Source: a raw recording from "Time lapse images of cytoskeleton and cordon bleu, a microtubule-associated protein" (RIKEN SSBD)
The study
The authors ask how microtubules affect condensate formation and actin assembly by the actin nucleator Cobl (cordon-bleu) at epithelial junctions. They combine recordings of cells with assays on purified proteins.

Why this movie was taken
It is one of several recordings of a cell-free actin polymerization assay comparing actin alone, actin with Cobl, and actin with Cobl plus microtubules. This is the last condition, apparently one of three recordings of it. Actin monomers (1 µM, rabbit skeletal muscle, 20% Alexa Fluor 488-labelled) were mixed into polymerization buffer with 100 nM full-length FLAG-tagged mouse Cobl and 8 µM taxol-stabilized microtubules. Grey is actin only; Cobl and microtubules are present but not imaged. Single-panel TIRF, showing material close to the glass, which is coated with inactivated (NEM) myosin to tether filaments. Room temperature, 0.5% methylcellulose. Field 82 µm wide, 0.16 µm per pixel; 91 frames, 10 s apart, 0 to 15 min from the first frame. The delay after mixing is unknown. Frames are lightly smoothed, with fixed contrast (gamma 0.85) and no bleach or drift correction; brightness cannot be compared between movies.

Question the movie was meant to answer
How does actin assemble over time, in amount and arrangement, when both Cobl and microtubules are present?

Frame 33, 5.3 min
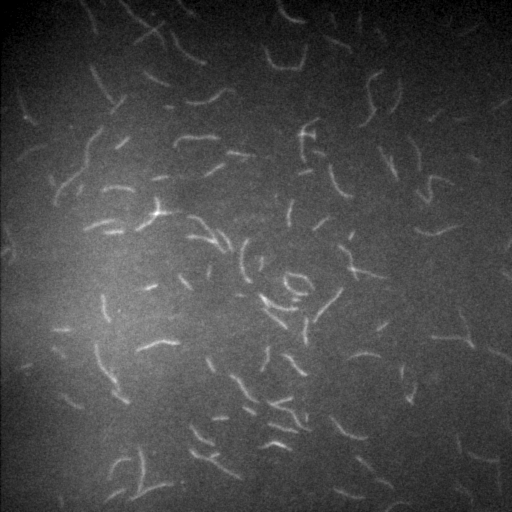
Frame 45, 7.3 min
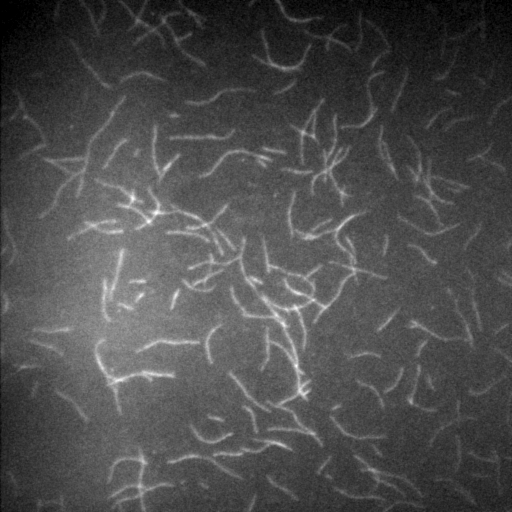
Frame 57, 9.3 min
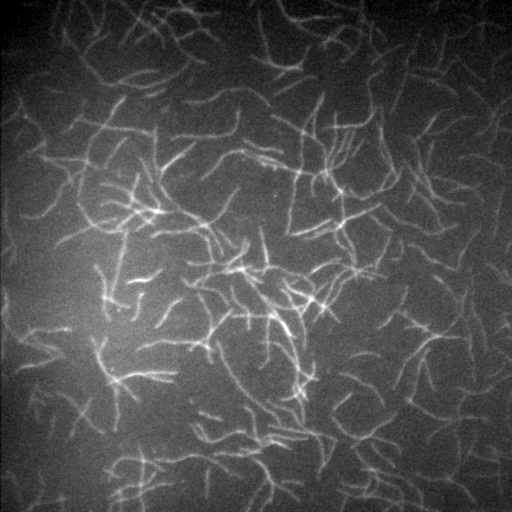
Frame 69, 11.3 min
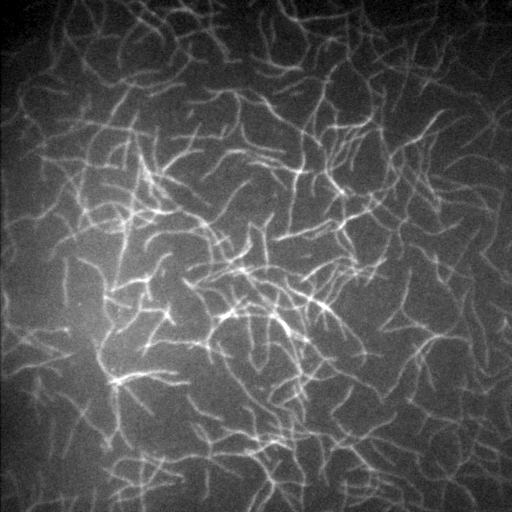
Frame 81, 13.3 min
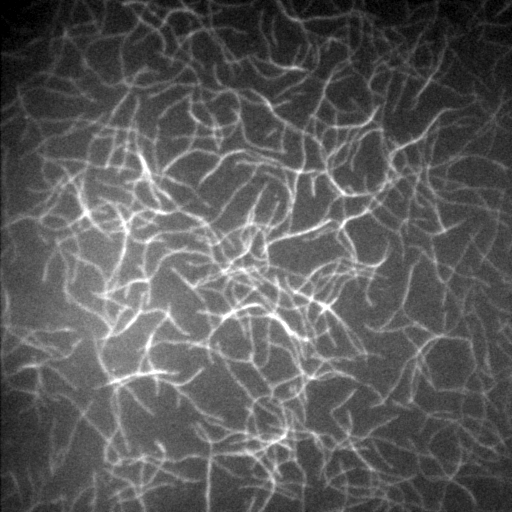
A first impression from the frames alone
A few fixed foci keep gaining arms and become aster-like nodes. Seen: the upper-left node is a bright point with short arms by 4.2 min. It has about three arms meeting at one spot by 6.0 min and lies within a dense bright patch by 11-15 min. The lower-left star behaves similarly from about 5 min and becomes a bright focus with a fan of arms by 10.7 min. The notes describe such figures as chance meetings. Repeated convergence on the same points could instead mean a hidden sticky or nucleating site, such as a Cobl cluster, a Cobl condensate or a microtubule end. The study concerns Cobl condensates, so this alternative matters. Brightness alone could come from overlap.

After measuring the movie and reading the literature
Actin "stars" match chance crossings and controls
Star-like meeting points of actin filaments form and stay in place, but in the six recordings examined they are generally no more common than random overlap predicts and also appear in actin alone, so nothing here calls for a hidden Cobl or microtubule hub, although a few such hubs could go undetected.

Only actin fluoresces in this assay, so a star of filaments may be filaments that happen to meet, or filaments held by an unseen Cobl cluster or microtubule. The direct test, labelling both, cannot be run here. What follows tests the pattern, not the molecule.

All three named stars are real and stationary. Only the lower-left one clearly keeps gaining arms, from four at frame 34 to five or six late. The upper-left one has four arms by frame 26 and four at frame 81, while its brightness falls; the right one fluctuates between four and six. No bright seed preceded the arms.

Node frequency mostly fits chance. At frame 46 there are 62, 29 and 2 nodes with at least three, four and five arms, against 67, 32 and 4.5 for random placement at matched length and density. At the same filament length, actin alone gives 57/23/4 and 52/24/2, Cobl alone 70/24/1, and the three microtubule movies 62/29/2, 43/9/2 and 82/36/9. Arm gain does not separate the conditions either: nodes with four or more arms gained another in 5 of 18 cases with Cobl and microtubules and 4 of 17 in actin alone. Actin alone also shows convincing single stars.

Some measurements go the other way. One microtubule replicate, MT3, exceeds the null for five-arm nodes (9 against 5.3; 20 against 13.8 with a larger ring), although merging neighbouring nodes removes most of this (7 against 5.8). Three-arm nodes attract more new filament than mid-filament sites in 5 of 6 movies, both actin-alone movies included. The node with the strongest later growth is in an actin-alone movie, ctrl2. These hint at some generic stickiness or bundling, not at Cobl.

Sensitivity is limited. Ten planted stars are detected, three to five are not. The simulation also tends to overestimate crossings, notably in MT2, which could mask a small excess.

Projection is part of the explanation: filaments at slightly different heights and below optical resolution overlap into bright crossings. Their fixed position is expected from tethering and crowding (inference). Methylcellulose at this concentration bundles actin (PMC2443286), and at higher concentration forms actin asters with no hub protein (PMC9481034).

The source paper could not be read; the record does not mention nodes. The reader's stated refutation condition, equal frequency in actin alone or in random simulation, is met within these limits. Interest is low.

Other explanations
(1) Cobl cluster, condensate or microtubule end as hub, about 0.06. Predicts more multi-arm nodes and more arm gain with Cobl+MT than in actin alone: 5 of 18 versus 4 of 17 gained. Ten planted stars raise MT1's 5+ count from 4.5 to 14, but three or five raise the merged count only from 4.9 (SD 2.7) to 6.1 or 7.0, so a few hubs are not excluded.
(2) Generic sticky site present in every condition (NEM-myosin clump, actin aggregate, glass defect), about 0.14 as the cause of some stars. Fits the ctrl3 star, which assembles within about 20-40 s, and ctrl2's high arm gain. Not tested directly.
(3) Methylcellulose bundling: a likely contributor to near-parallel arms, not exclusive of the above; known at 0.5%, not measured here.
(4) Drift, duplicated frames: excluded. Projection of filaments at different heights in the TIRF layer, and overlap at diffraction-limited resolution, are not artefacts to be excluded: they are part of the leading explanation.
(5) Choosing striking cases: MT1 had 29 to 50 nodes with 4+ arms at frames 46-55.

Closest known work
Nearest opened: PMC9481034 (passages): actin aster networks assembled by methylcellulose alone, no hub protein. Same: actin stars, methylcellulose. Different: 11.9 µM actin, 2% methylcellulose, thick mm-scale bundle networks.
PMC2443286 (passages opened): 0.5% methylcellulose gives actin bundle networks at 9.5 µM actin. Same crowder and concentration; no star counts.
PMC4559358 (passages opened): Cobl nucleation and its calcium/calmodulin control; nothing on multi-arm foci in the passages read.
PMC10367440 (abstract only): microtubule asters from crosslinker condensates; analogue of the hub idea, other filament.
PMC2538570 (abstract only): branched actin to bundles, with Arp2/3 and fascin, absent here.
Left as new: nothing beyond a negative count in this dataset.

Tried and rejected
- First random null discarded: simulated lines too dim for the segmentation; rebuilt in a check.
- 20 px density matching: most observed counts at or below null, but this null absorbs part of any real clustering.
- New filament near 4+ arm nodes versus mid-filament: MT1 1.86 vs 2.37, MT2 1.33 vs 1.73, MT3 1.19 vs 2.47, ctrl2 1.31 vs 1.49, ctrl3 0.61 vs 1.07, Cobl 1.05 vs 1.04. At 3-arm nodes it was HIGHER than mid-filament in 5 of 6 movies, both controls included (MT1 2.66 vs 2.37, MT2 2.46 vs 1.73, ctrl2 2.36 vs 1.49, ctrl3 1.54 vs 1.07, Cobl 2.13 vs 1.04; MT3 2.29 vs 2.47): against pure chance, but not specific to Cobl or microtubules. No planted control, so weak either way.
- Share of 3+ arm nodes gaining an arm, against mid-filament sites: MT1 0.24/0.29, MT2 0.10/0.24, MT3 0.46/0.25, ctrl2 0.46/0.17, ctrl3 0.04/0.19, Cobl 0.19/0.28. MT3 and ctrl2 go against pure chance; simulated nodes without hubs gave 0.38 (SD 0.11), a check.
- The growth simulation reached shorter lengths (about 2070 to 4440 px) than the movies (about 2900 to 5500), so its match is approximate.

